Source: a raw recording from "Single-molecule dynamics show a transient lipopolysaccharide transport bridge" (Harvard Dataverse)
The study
The authors label one subunit of the machine (LptA, B, C, D or E) with a dye and film single molecules in bacteria (inferred to be live Escherichia coli) by TIRF microscopy. By general knowledge, these proteins carry LPS from the inner to the outer membrane. Recordings are made either fast, for tracking, or slower, for spot lifetimes; some sets use arabinose induction or LpxC inhibition.

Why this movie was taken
It is one of many lifetime recordings, here of untreated cells. Grey is labelled LptC, the inner-membrane-anchored subunit; tag and exact dye are unknown. Only the cell side next to the coverslip is lit, and cell outlines are not shown. The movie has 150 frames, 0.50 s apart (0 to 74.8 s), the start of a 200 s recording; exposure is unknown and no stimulus is recorded. It is a spot-rich 30.7 µm crop at 0.080 µm per pixel, lightly smoothed, with a static background subtracted and fixed contrast; the brightest objects saturate. Bleaching and drift are not corrected. Spots can also vanish by bleaching, blinking or leaving the lit zone, and some may be dye stuck to the glass.

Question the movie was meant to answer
How long do individual LptC spots remain visible, and do they stay in place or move?

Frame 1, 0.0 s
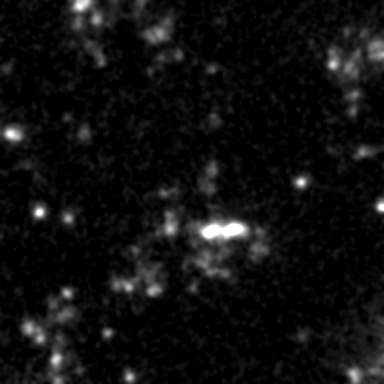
Gram-negative bacteria such as E. coli coat their outer membrane with LPS that must cross the aqueous periplasm. From other work, the ATPase LptB, with LptF and LptG, pulls LPS out of the inner membrane and pushes it onto LptC. LptC, held by a single transmembrane helix, passes it to LptA, whose jellyroll domains form a bridge to LptD and LptE in the outer membrane. An LptC outside a bridge should diffuse within the inner membrane, whereas one joined to LptD/E should be held nearly still. How long a spot stays in place could therefore report how long a bridge lasts, provided dye loss does not end it first.

At this starting point, labelled LptC is unevenly distributed among the cells. Compact, isolated spots could each be one or a few LptC molecules, or dye stuck to the glass. Irregular patches a few micrometres across, with brighter points inside, probably mark the lit faces of cells carrying several LptC molecules, some perhaps blurred by diffusion. The saturated pair, with centres about 1.7 µm apart, is too bright to read as ordinary single molecules; aggregates or one heavily labelled cell are possible. Movement and lifetime cannot yet be judged.

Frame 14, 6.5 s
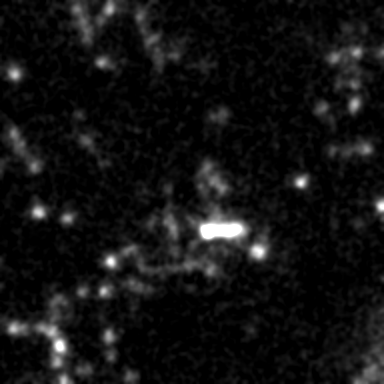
LptC now shows two kinds of behaviour. In the patches, spots rearrange between successive views, forming chains and smears. This favours the earlier idea that many LptC molecules there are diffusing in the inner membrane, probably not held by a bridge, though crowding prevents following individuals. The long faint streaks are probably several molecules or curved cell edges rather than one path.

Several isolated spots stay in place for the full 6.5 s, as bridge-bound LptC should, but dye on the glass would look the same. More telling is a compact spot left of the central patch: absent at 3.0 s, it is present by 4.5 s and holds its position through 6.5 s. LptC may have been captured into a bridge there, although new dye attachment or blinking also fits. Near the left edge, a bright spot that persisted to 3.0 s gives way to an elongated signal by 4.5 s, suggesting possible release or bleaching that left other molecules visible.

The saturated pair merges into a rod about 3.5 µm long, favouring one heavily labelled cell.

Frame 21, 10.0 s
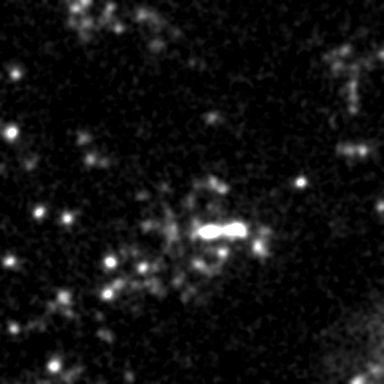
LptC keeps switching between mobile and held states, and the holds now range from about a second to several. Near the left edge, the elongated signal resolves into a compact spot at one end by 8.0 s, which stays there through 10.0 s; a diffusing LptC was probably captured, perhaps into a bridge. Lower on the same edge, a compact LptC spot appears abruptly at 8.5 s and does not move through 10.0 s, a clean arrival that dye landing would also produce. Left of the rod, one spot stands still from 7.5 to 8.5 s and is gone by 9.0 s, which suggests a brief encounter or early bleaching. Its neighbour below appears at 7.5 s, then lies about 0.6 µm away by 9.5–10.0 s, so LptC either slipped and was held again or another molecule replaced it.

The spot that arrived by 4.5 s is still in place, at least 5.5 s later. Capture into a stable bridge remains plausible, as does dye on the glass.

The rod splits and re-merges repeatedly, so its earlier merging is weak evidence for a single cell; focus changes could produce it.

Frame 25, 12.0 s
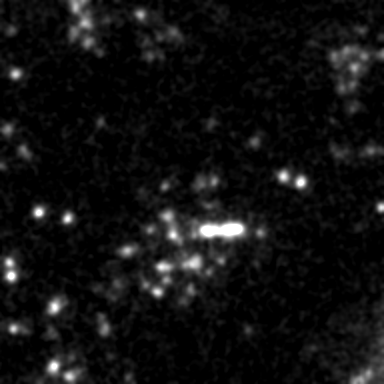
LptC molecules are both gaining and losing held positions within two seconds. Beside a steady spot to the right of and above the rod, a second LptC spot appears about 1.5 µm away at 11.0 s and is still there at 12.0 s. Another arrives at 11.5 s just below a fixed spot at the left edge and stays for the next frame. Capture of a diffusing LptC into a bridge would look like this, as would dye landing or unblinking.

At the left margin of the central patch, a bright spot held through 10.5 s is gone at 11.0 s and does not return. Focus softens briefly then, but steady neighbours survive, so release or bleaching is likelier; one abrupt loss cannot separate them. If this is the 4.5 s arrival, it stayed roughly 6 s. In contrast, a left-edge spot fades and broadens after 11.0 s, which might reflect LptC becoming mobile.

In the central and upper-right patches, LptC keeps rearranging every half second, supporting a largely unbound pool.

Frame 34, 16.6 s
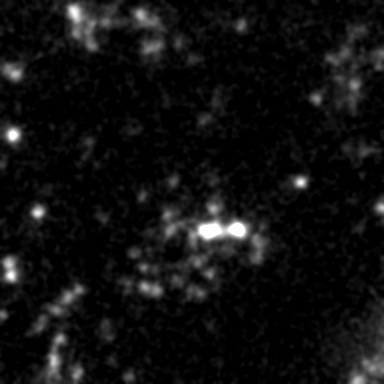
LptC's held positions are now sorting into brief and lasting ones. The newcomer beside the steady spot to the right of and above the rod is gone by 12.6 s, after about 1.5 s, while its neighbour remains. Such a short stay could be a failed or short-lived bridge, but bleaching, blinking or dye detachment would also fit. In contrast, a spot left of the central patch that had stood there since the start dims by 12.6 s and is lost by 13.6 s, after about 13 s, so this is the end of a long hold. The one beside it, equally old, persists to 16.6 s, which makes a focus change unlikely. The close pair at the left edge lasts throughout, so its recent arrival has probably been held for at least 5 s.

Within the central patch, one LptC spot keeps its place through 13.6 s, smears at 14.1 s and is gone by 15.1 s, consistent with a temporary hold in an otherwise mobile pool. At lower left, compact spots give way to shifting chains, up to about 4–5 µm long at 16.6 s, probably several mobile molecules along cell edges. A bright left-edge spot seen only at 16.6 s may be another capture.

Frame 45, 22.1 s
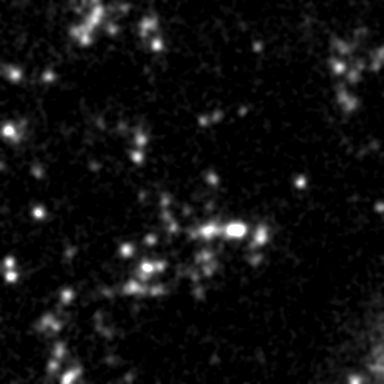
The mobile LptC pool is still feeding held positions. Near the upper-left edge, LptC appears beside a steady spot at 17.6 s and is still there at 22.1 s. Two more spots, above and left of the central patch, are in place at 21.1 s and unmoved at 22.1 s. Capture into bridges would do this, as would dye landing or unblinking. The long-lived class also strengthens: the close left-edge pair has now lasted over 10 s.

Other LptC is only briefly held. In the central patch, one compact spot holds from 18.1 to 19.1 s, gives way to diffuse signal by 20.1 s, then a compact spot is back about 0.3 µm away from 21.1 to 22.1 s. Blinking, or a second LptC reaching nearly the same site, could explain this, so a disappearance need not mean release. The bright left-edge arrival at 16.6 s was not a one-frame event: it persists, elongates by 20.1 s and ends about 0.5 µm away, probably through slippage or a second molecule joining.

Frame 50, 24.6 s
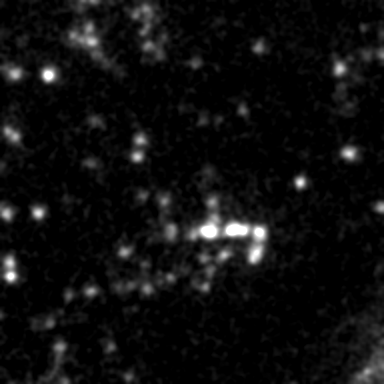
LptC held positions are turning over fastest within the central patch. Its brightest compact spot dims within half a second and gives way to diffuse, shifting signal by 23.1 s; a strong spot on its left margin drops abruptly to a weak one near the same place. Release would explain the first loss, while the second looks more like one of several labelled molecules leaving or bleaching. Beside the rod's right end, diffuse LptC at 23.1 s sharpens into two bright spots about 2 µm apart from 23.6 s, both still brightening at 24.6 s, the largest gain of this interval and more than one molecule.

Capture may be visible in the right half of the field. Faint, diffuse LptC signal occupies one region at 23.1–24.1 s, then a bright compact spot stands there at 24.6 s. A mobile LptC that stopped would look like this, though one frame cannot show a lasting hold. Left of the held pair above the central patch, another LptC is bright for only about 1.5 s. A steady upper-left spot brightens at 23.6 s and stays bright, perhaps as a second LptC joins within the resolution limit.

The pair above the patch has now held for at least 3.5 s, and the close left-edge pair also persists, consistent with bridges or stuck dye.

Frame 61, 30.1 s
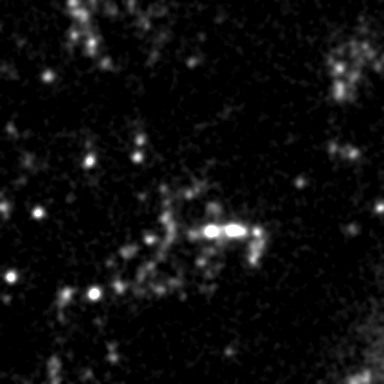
LptC's long-lived holds are beginning to end one at a time. The upper member of the close left-edge pair is gone by 25.6 s after about 17 s and does not return, while the lower stays put through 30.1 s. At the upper-left edge, the spot that had stood there since about 5.5 s vanishes between 29.6 and 30.1 s, after roughly 24 s; its later-arriving neighbour only dims. To the right of and above the rod, the spot present from the start loses about half its signal at 27.6 s and does not recover when focus, soft from 27.6 to 28.6 s, sharpens again. Partial loss there suggests more than one dye. Local release or bleaching explains these losses better than focus.

New holds still form. Near the lower-left chains, a weak spot brightens and elongates by 26.6 s, then stands compact from 28.1 to 30.1 s, probably as neighbouring LptC molecules resolve to one held site. Left of the held pair above the central patch, LptC flickers at 27.1 s and is steady from 28.1 s; right of the pair, another lasts about 3 s.

The pair's lower spot nearly vanishes at 26.6 s and returns in place by 27.1 s. Such blinking means that brief gaps would make bridge lifetimes look too short.

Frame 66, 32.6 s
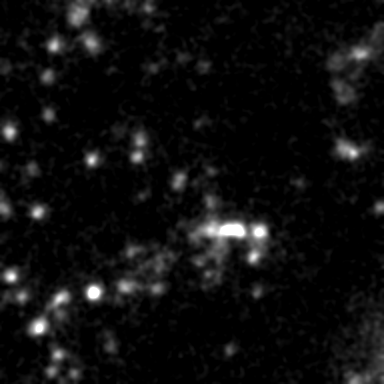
LptC gains several held positions almost together. Around the steady upper-left spot, one spot appears at 31.6 s, a weak one visible from 31.1 s persists, and one at the left edge brightens sharply at 31.6 s; all remain at 32.6 s. The steady spot does not brighten, so better focus alone is unlikely. Captures into bridges are possible, as are dye landing or part of a cell entering the lit zone.

At lower left, LptC shows a slower approach to a hold: faint signal at 30.6 s strengthens, stays elongated in nearly one place, then becomes compact by 32.6 s. A mobile molecule may be settling, or neighbours disappearing. In the central patch, the curved chain disperses within a second, as expected of unbound LptC.

The very bright spot beside the lower-left chain weakens at 31.6 s, then recovers in place by 32.6 s while its neighbours persist. Blinking of one among several dyes fits better than release and recapture.

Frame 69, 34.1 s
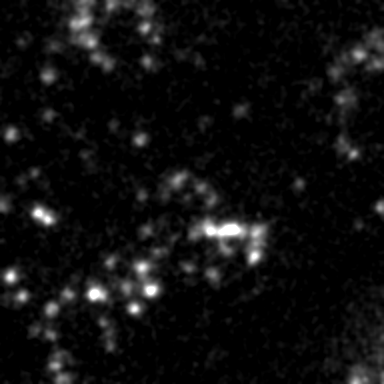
LptC is shifting from a mobile crowd to several held positions between the lower-left chain and the central patch. Diffuse signal there at 32.6 s gives way to one compact spot at 33.1 s, a second at 33.6 s and a third at 34.1 s. The first two stay in place once formed, as expected if diffusing LptC is captured into bridges one at a time, though dye landing also fits. At the left, LptC joins a steady spot about 1 µm away from 33.1 s and remains.

Holds also end. The bright spot left of the pair above the central patch is lost abruptly at 33.1 s, after about 5 s. The pair's lower member dims, then is gone by 33.6 s after about 13 s, while the upper persists; since it blinked earlier, release is not certain. The left-edge spot that brightened at 31.6 s fades by 33.6 s and returns in place at 34.1 s, again favouring blinking. A compact lower-left spot, possibly the one thought to be settling, breaks into weaker signals, so any hold was brief.

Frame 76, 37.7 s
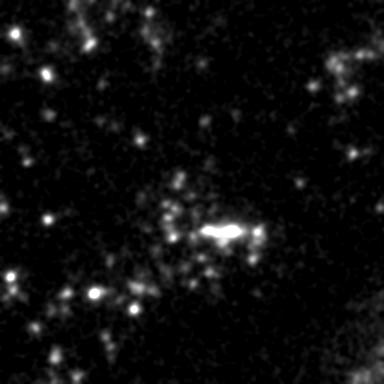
LptC's holds are sorting into brief and lasting ones. Of the three spots that formed between the lower-left chain and the central patch, only the lowest stays compact and unmoved to 37.7 s. The other two give way to weak, shifting signal between 36.1 and 37.1 s, so most of these captures, if real, did not mature into lasting bridges. Focus softens at 34.6–35.1 s, but both losses outlast its recovery. More telling for lifetimes, the left pair about 1 µm apart loses its upper member, the older one, in place since 0.0 s: it is weaker at 36.1 s and gone by 36.6 s, after at least 36 s, while the 33.1 s newcomer beside it holds. Release or bleaching fits either case.

LptC also gains positions. The steady upper-left spot brightens by 36.1 s and stays bright, probably a second LptC joining or dye recovering, since an isolated neighbour does not brighten as much. Above it, a new spot, faint at 36.6 s, is bright at 37.1–37.7 s.

In the central patch, the arc disperses and other chains form, consistent with a persistent mobile pool.

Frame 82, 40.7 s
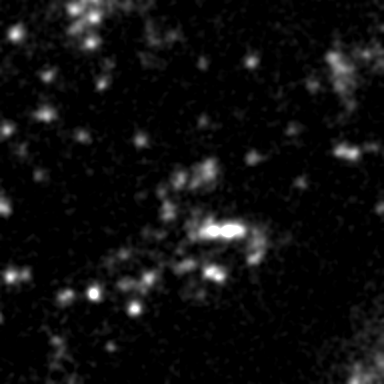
LptC again loses held positions one at a time while the mobile pool supplies new ones. The steady upper-left spot drops sharply at 39.2 s and stays dim through 40.7 s without moving. This strengthens the idea that a second labelled LptC had joined it, then left or bleached about 3 s later. The bright spot near the left edge that arrived at 33.1 s weakens slightly at 38.2 s and is gone by 38.7 s, outlived by about 2 s after its partner's loss. A dye that went dark partway through one exposure could give that last dimmer view, so it does not by itself show more than one dye. Focus softens slightly around 39.2 s, but neither signal recovers afterward.

Below the rod, diffuse LptC gathers from 39.2 s into two adjacent bright sites by 40.7 s, as mobile molecules slowing or stopping would. To the left of them in the same band, a compact spot forms by 39.7 s and keeps its place. An isolated spot in the upper middle appears by 39.7 s and holds for 1 s, so capture or dye landing is possible. In contrast, the lowest of the three captures seen around 33–34 s remains fixed after more than 7 s, while the central patch's left-hand chain disperses within about 1 s.

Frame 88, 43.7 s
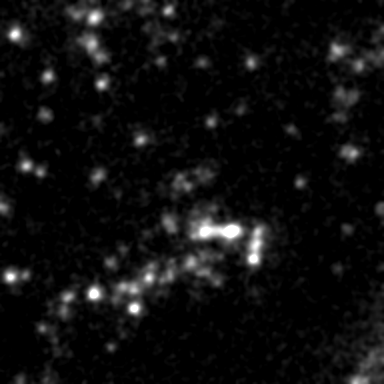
LptC's mobile pool is overtaking several of the newest holds. The two bright sites below the rod lose one member by 41.2 s and dissolve into weak, shifting signal by 41.7 s, so those molecules paused for about a second at most rather than settling into lasting bridges. By 43.7 s, LptC forms a beaded band from there to the lower-left chain. At more than 6 µm, it is longer than a typical *E. coli*, so probably spans adjacent cells. One bead, in place since 39.7 s, does not move as the rest forms around it.

Beside the rod, LptC sharpens from a diffuse arc into a row about 3 µm long, with a bright spot at its lower end from 42.7 s. That end had already been occupied, with varying brightness, since about 24.6 s, so this looks like refilling or unblinking rather than a first capture.

Among isolated spots, one above the left-edge pair lasts only from 41.7 to 42.2 s, while another farther up appears at 42.2 s and holds. The spot above and to the right of the central patch is gone by 42.7 s and does not return. By contrast, the lowest of the captures seen around 33–34 s has held for over 9 s, still compatible with a bridge or stuck dye.

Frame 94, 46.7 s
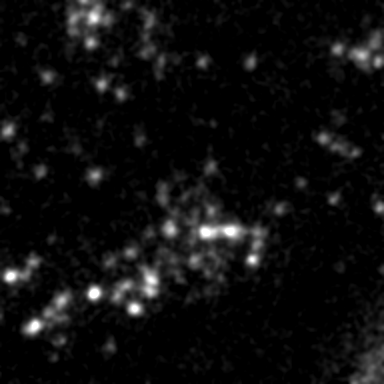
LptC shows how different its stays can be even where it gathers most densely. In the band below the rod, the diffuse signal sharpens into separate spots at 44.7–45.2 s, then most of it blurs by 46.2 s, so these molecules probably paused without forming lasting bridges. Two sites do not follow: the lowest of the captures seen around 33–34 s stays fixed, now for over 12 s, and a spot just above it remains occupied at one place for about 7 s.

Left of the rod, LptC is compact at 44.2–44.7 s, diffuse at 45.2 s, and compact again from 46.2 s about 0.4 µm away, suggesting recapture nearby or a second molecule. Just above the rod, another spot brightens at 44.7 s and holds. The row beside the rod loses its upper part after 44.7 s, leaving LptC held at its lower end. To the right, LptC arrives at an isolated, previously empty position at 44.2 s and stays, as capture or dye landing would produce.

Elsewhere, the bright upper-left-edge spot is gone by 45.2 s after about 8 s, through release or bleaching. The rod's left end dims at 44.2 s and recovers while its right end stays bright, so its splitting is not simply focus, as suggested earlier; dye blinking or LptC rearrangement could contribute.

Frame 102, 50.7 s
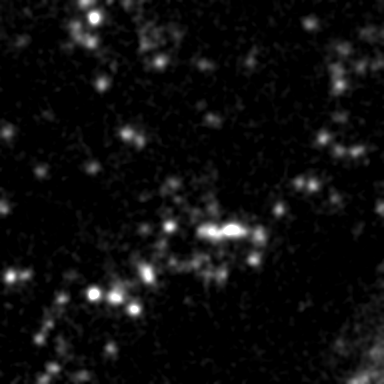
LptC left of the rod repeatedly returns to one small region without settling. It blurs by 48.2 s, is compact at 48.7 s, spreads at 49.2 s and is compact again at 50.7 s, mostly within 1 µm. LptC may be pausing and escaping there, or different molecules may take turns; a single lasting bridge is unlikely.

In the band below, a double signal gives way by 48.2 s to one compact spot that brightens, then elongates by 50.7 s, probably as another LptC arrives. It sits at the site occupied since about 39.7 s, so LptC has been present there for some 11 s. Beside it, the lowest of the 33–34 s captures is still fixed after more than 16 s.

Elsewhere, two upper-left spots vanish together by 47.2 s while the one between them persists, so local release or bleaching fits. One of them is the steady upper-left spot of 17.6 s, ending a stay of about 30 s. The bright lower-left spot breaks into weaker, shifting signals by 48.2 s, suggesting several LptC molecules. New spots arrive at upper right (49.2 s) and beside a steady spot above and right of the rod (50.2 s); both remain, possibly as captures.

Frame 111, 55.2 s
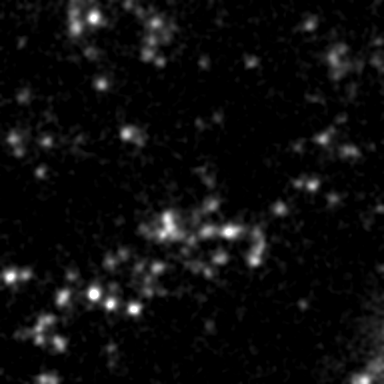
LptC is mostly pausing and spreading again in the crowded cells, while a few neighbours stay held. Left of the rod, the compact spot blurs by 51.2 s, stretches into a streak at 52.2–53.7 s, then brightens into an irregular cluster by 55.2 s, more like several mobile molecules gathering than one bridge. In the band below, the elongated spot spreads at 51.2 s and is gone by 52.2 s, ending about 12 s of occupancy at that site. A bright spot near there at 54.2 s is weaker by 55.2 s.

Between two steady band spots, diffuse LptC resolves into a compact spot that holds from 53.2 to 55.2 s, a possible capture. Beside the steady upper-left spot, LptC is very bright at 53.2–54.2 s and dimmer by 55.2 s, suggesting several molecules pausing together.

The 50.2 s arrival stays bright throughout, while the older spot beside it, present since the start, fades and flickers faintly in place from 51.7 s. Nearer the rod, another held spot nearly fades out at 52.7–54.2 s and recovers in place by 55.2 s, so blinking again mimics release. The rod dims at 55.2 s while nearby spots stay bright, arguing against focus and suggesting bleaching, blinking or rearrangement of its many dyes.

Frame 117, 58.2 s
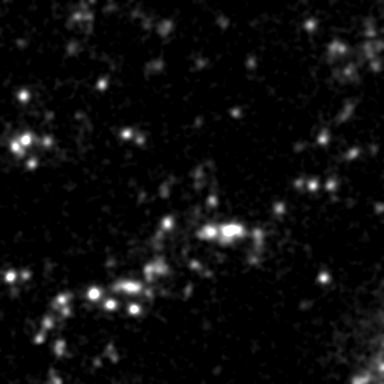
LptC gains several apparent holds near the left edge and at the right of the field. An LptC spot above the left-edge pair appears at 55.7 s and stays put. Beside the pair, a second bright spot is present by 56.2 s and keeps its place, while signal around it merges and separates, so other molecules probably still shift there. At the right, one spot joins the 50.2 s arrival and its faint older neighbour in a row of three at 56.7 s, and an isolated one appears lower down at 57.2 s. Both remain, through capture or dye landing.

Left of the rod, the irregular LptC cluster condenses by 56.2 s, then weakens and ends compact about 0.5 µm away, again a pause rather than a firm hold. In the band, a brief spot at 55.7 s is lost, and another forms about 0.7 µm away at 57.7 s but elongates at once. The possible capture between the steady spots has now lasted 5 s.

At the upper left, the bright shifting LptC disperses by 57.7 s, and the steady spot beside it, held since 40.2 s, is lost in the same half-second after about 17 s, through release or bleaching. The rod brightens again by 56.2 s, so its earlier dimming was not permanent bleaching.

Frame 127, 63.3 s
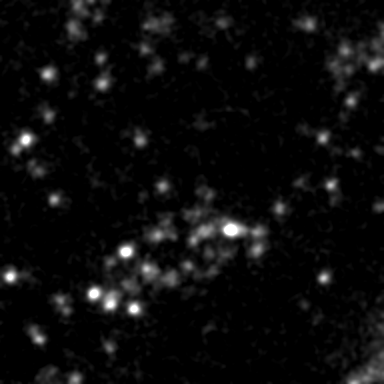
LptC loses several holds while its mobile pool spreads below and left of the rod. The rod's left part shrinks to a compact spot at 60.7 s, is weak by 61.7 s and diffuse at 63.3 s, while its right part stays saturated. LptC there may be moving away or bleaching in part, as diffuse signal gathers alongside.

The row of three at the right loses its left member at 59.2 s and its middle one, the 50.2 s arrival, by 62.2 s. The left site had been occupied since the start, yet weak signal is back there at 62.8 s, so its three-second gap may be blinking or a new LptC. The spot above the left-edge pair, bright since 55.7 s, is gone by 58.7 s, as is a spot above the central patch held since 50.2 s. Focus is still sharp then and neither returns; release or bleaching is likelier. The dim spot right beside that second loss, upper member of the older pair, survives.

Among gains, this survivor strengthens from 60.7 s, while a weak spot left of the rod brightens sharply at 63.3 s, perhaps as more molecules join. LptC also reappears at 62.2 s at the steady upper-left site, empty since 47.2 s, and stays. The possible capture between the steady band spots has lasted 10 s, and the isolated right-hand arrival 6 s, consistent with bridges or stuck dye.

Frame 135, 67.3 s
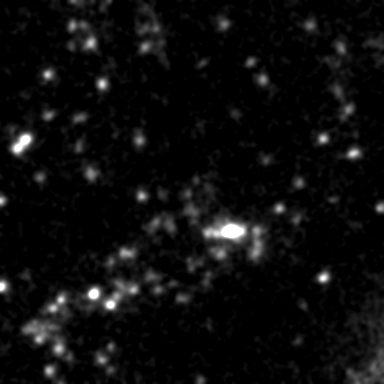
LptC loses long-held positions in different ways while the mobile pool keeps reshuffling. In the band, the lower-right steady spot, the lowest of the captures seen around 33–34 s, is slightly dimmer at 63.8 s and gone by 64.3 s. It never left its place in about 31 s, before release or bleaching. The possible capture beside it remains at 14 s, and the isolated right-hand arrival at 10 s. Just above the band, a bright LptC spot weakens from 65.3 s but stays put, suggesting several dyes lost or blinking in turn.

More telling, the bright left-edge spot, which arrived at 11.5 s, keeps its place through 66.8 s, about 55 s in all and the longest continuous stay so far. At 67.3 s its site is empty and a bright spot lies about 1 µm away, while neighbours are unmoved. That could be LptC released into the membrane, though loss plus a new arrival also fits.

At lower left, LptC gathers by 64.8 s, then spreads into shifting signal, as mobile molecules would. New spots above and left of the central patch last at least 0.5–1.5 s. The rod's left part returns by 64.8 s, so its earlier loss was not permanent bleaching of all its dyes.

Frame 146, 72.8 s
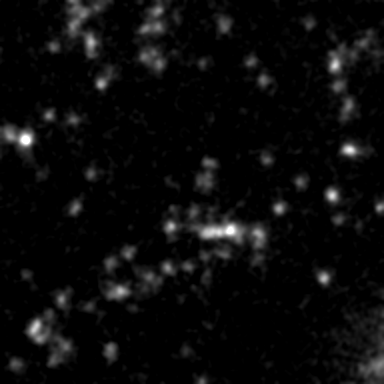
LptC loses two of its brightest holds in the band. Both stand compact at 68.3 s, the right-hand one already dimmer; by 69.3 s the left one is gone and its neighbour is reduced to weak, shifting signal. The left one is the spot that had stood beside the lower-left chains since about 28 s, so it lasted some 40 s; the right-hand one, the 53.2 s capture, lasted about 15 s. Focus softens at 68.3 s but has recovered by then, so release or bleaching fits.

Near the left edge, the spot that appeared about 1 µm from the lost 55 s hold does not settle there: it is gone by 68.3 s, and a compact spot over 1 µm away stands from 68.8 to 70.3 s. One LptC moving and pausing again would look like this, as would separate arrivals.

At lower left, LptC condenses from a broad patch at 68.3 s to a saturated spot at 70.3 s, then spreads into a weaker chain by 71.8 s: several molecules pausing together rather than one bridge. At the upper left, LptC lines up in a beaded row about 5 µm long at 70.3–71.8 s, then breaks up, leaving its lowest bead, which was there before, in place.

Among isolated spots, an arrival above the lower-left patch lasts only 1–2 s, whereas one at the right, present from 68.8 s, still holds. The 57.2 s right-hand arrival has now stayed over 15 s, compatible with a bridge or stuck dye. The rod dims at 72.8 s while its neighbours do not; it has recovered before.

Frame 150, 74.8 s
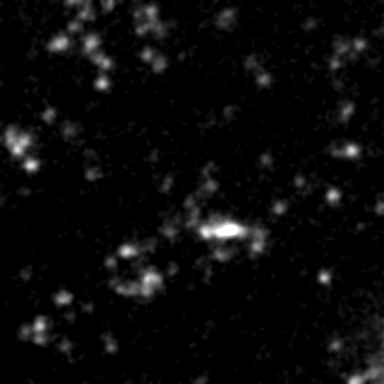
LptC ends this clip as it has behaved throughout: a mobile pool with a few lasting holds. At the left edge, the saturated LptC spot, in place since 56.2 s, stays put through 74.3 s, then gives way to an irregular, dimmer cluster at 74.8 s, so several molecules are probably moving apart or bleaching. A new spot about 2 µm away is already present at 73.3 s, so it cannot simply be LptC released in that breakup.

In the band, LptC condenses into bright sites by 74.3 s and spreads into an arc by 74.8 s, a brief pause. The spot at its upper left nearly vanishes at 73.3 s and returns in place, so blinking or reoccupation fits. Left of the rod, LptC is compact until 73.8 s, then diffuse. The rod has brightened again.

One isolated spot below the left-edge group, lit at 72.8 s, is gone by 73.3 s after a single view, whereas the 57.2 s right-hand arrival has held over 17 s. Stays thus range from under a second to almost a minute, but they set bridge lifetimes only after correction for bleaching, blinking and stuck dye.

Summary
LptC, anchored in the inner membrane, takes LPS from LptB2FG and passes it to LptA; from other work (PMC8727689), β-jellyroll domains of LptC, LptA and LptD form the bridge. A completed bridge should hold LptC nearly still, while unbridged LptC diffuses. Here LptC shows both behaviours. In the patches below and beside the rod, at lower left and in the upper corners, it rearranges every half second from 0 to 74.8 s, forming chains and smears, so a mobile pool persists. Some of this signal condenses into compact spots: three appeared in sequence at 33.1–34.1 s, of which two dispersed by 37–39 s and the lowest stayed fixed for 31 s. Around the rod, most stops lasted only a second or two, probably failed captures or mobile molecules crossing. Elsewhere a few holds were much longer: the left-edge arrival of 11.5 s stayed in place without a gap until 66.8 s (55 s), a bright spot by the lower-left chains from about 28 to 68.8 s, one at the left from the start to 36.1 s, and one at upper left from 17.1 to 46.7 s. The number of compact spots hardly changes from start to end, so losses were offset by new arrivals.

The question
The movie answers this partly. LptC does both: it moves in crowded patches and stays in place at discrete sites. Visible stays range from under a second to 55 s; about half of the new spots that stayed at least 3 s were gone by 5 s, and about a tenth passed 20 s, with a similar spread in a second recording of labelled LptC. The spot above and to the right of the rod, present from the start, lost half its signal at 27.6 s and was dark from 59.2 to 62.2 s, while a site at the right edge stays occupied but dims; the 57.2 s arrival still holds at 74.8 s. True bridge lifetimes are not settled. Blinking (26.6 s above the central patch; 52.7–54.2 s near the rod) shortens apparent stays, bleaching can end them, and stuck dye or replacement can lengthen them. In one LptC recording with dark gaps between exposures, long holds did not last longer in seconds, as bleaching alone would predict, but its different day and sparser sampling leave this open. Isolated arrivals with no mobile signal beforehand are especially weak evidence for capture. Crowding and half-second sampling hide individual paths.

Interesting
1. LptC seems to reuse sites. The upper-left site emptied at 47.2 s was filled again at the same place from 62.2 to 68.3 s, and one left of the central patch held LptC from 4.0 to 10.5 s and again from about 33 s. Such returns after at least 4 s of darkness were more frequent than at positions shifted by 0.6–1.3 µm (13 against about 2), though several come from one site, and a second LptC recording and an LptB one showed little or no clear excess. This could mark LptD/E-rich regions. Confidence is low, since long blinking or sticky glass could mimic it. Two-colour imaging with labelled LptD would test it.

2. Some held spots brighten or dim without moving, as the steady upper-left spot did at 36.1 and 39.2 s. Several LptC molecules, perhaps neighbouring bridges, may share a site. The intensity changes are fairly clear, the cause is not, and the longest holds saturate, so their dye number is unknown. Counting bleaching steps against a single-dye standard, at lower labelling, would help.

3. The rod stays in place but repeatedly splits, dims and recovers, sometimes at one end while neighbours are steady. It could be one cell rich in LptC or an aggregate with many blinking dyes. A similar saturated rod in another LptC recording shows it is not unique to this field. Confidence in either is low. Brightfield outlines, FRAP and a dye-only control would distinguish them.

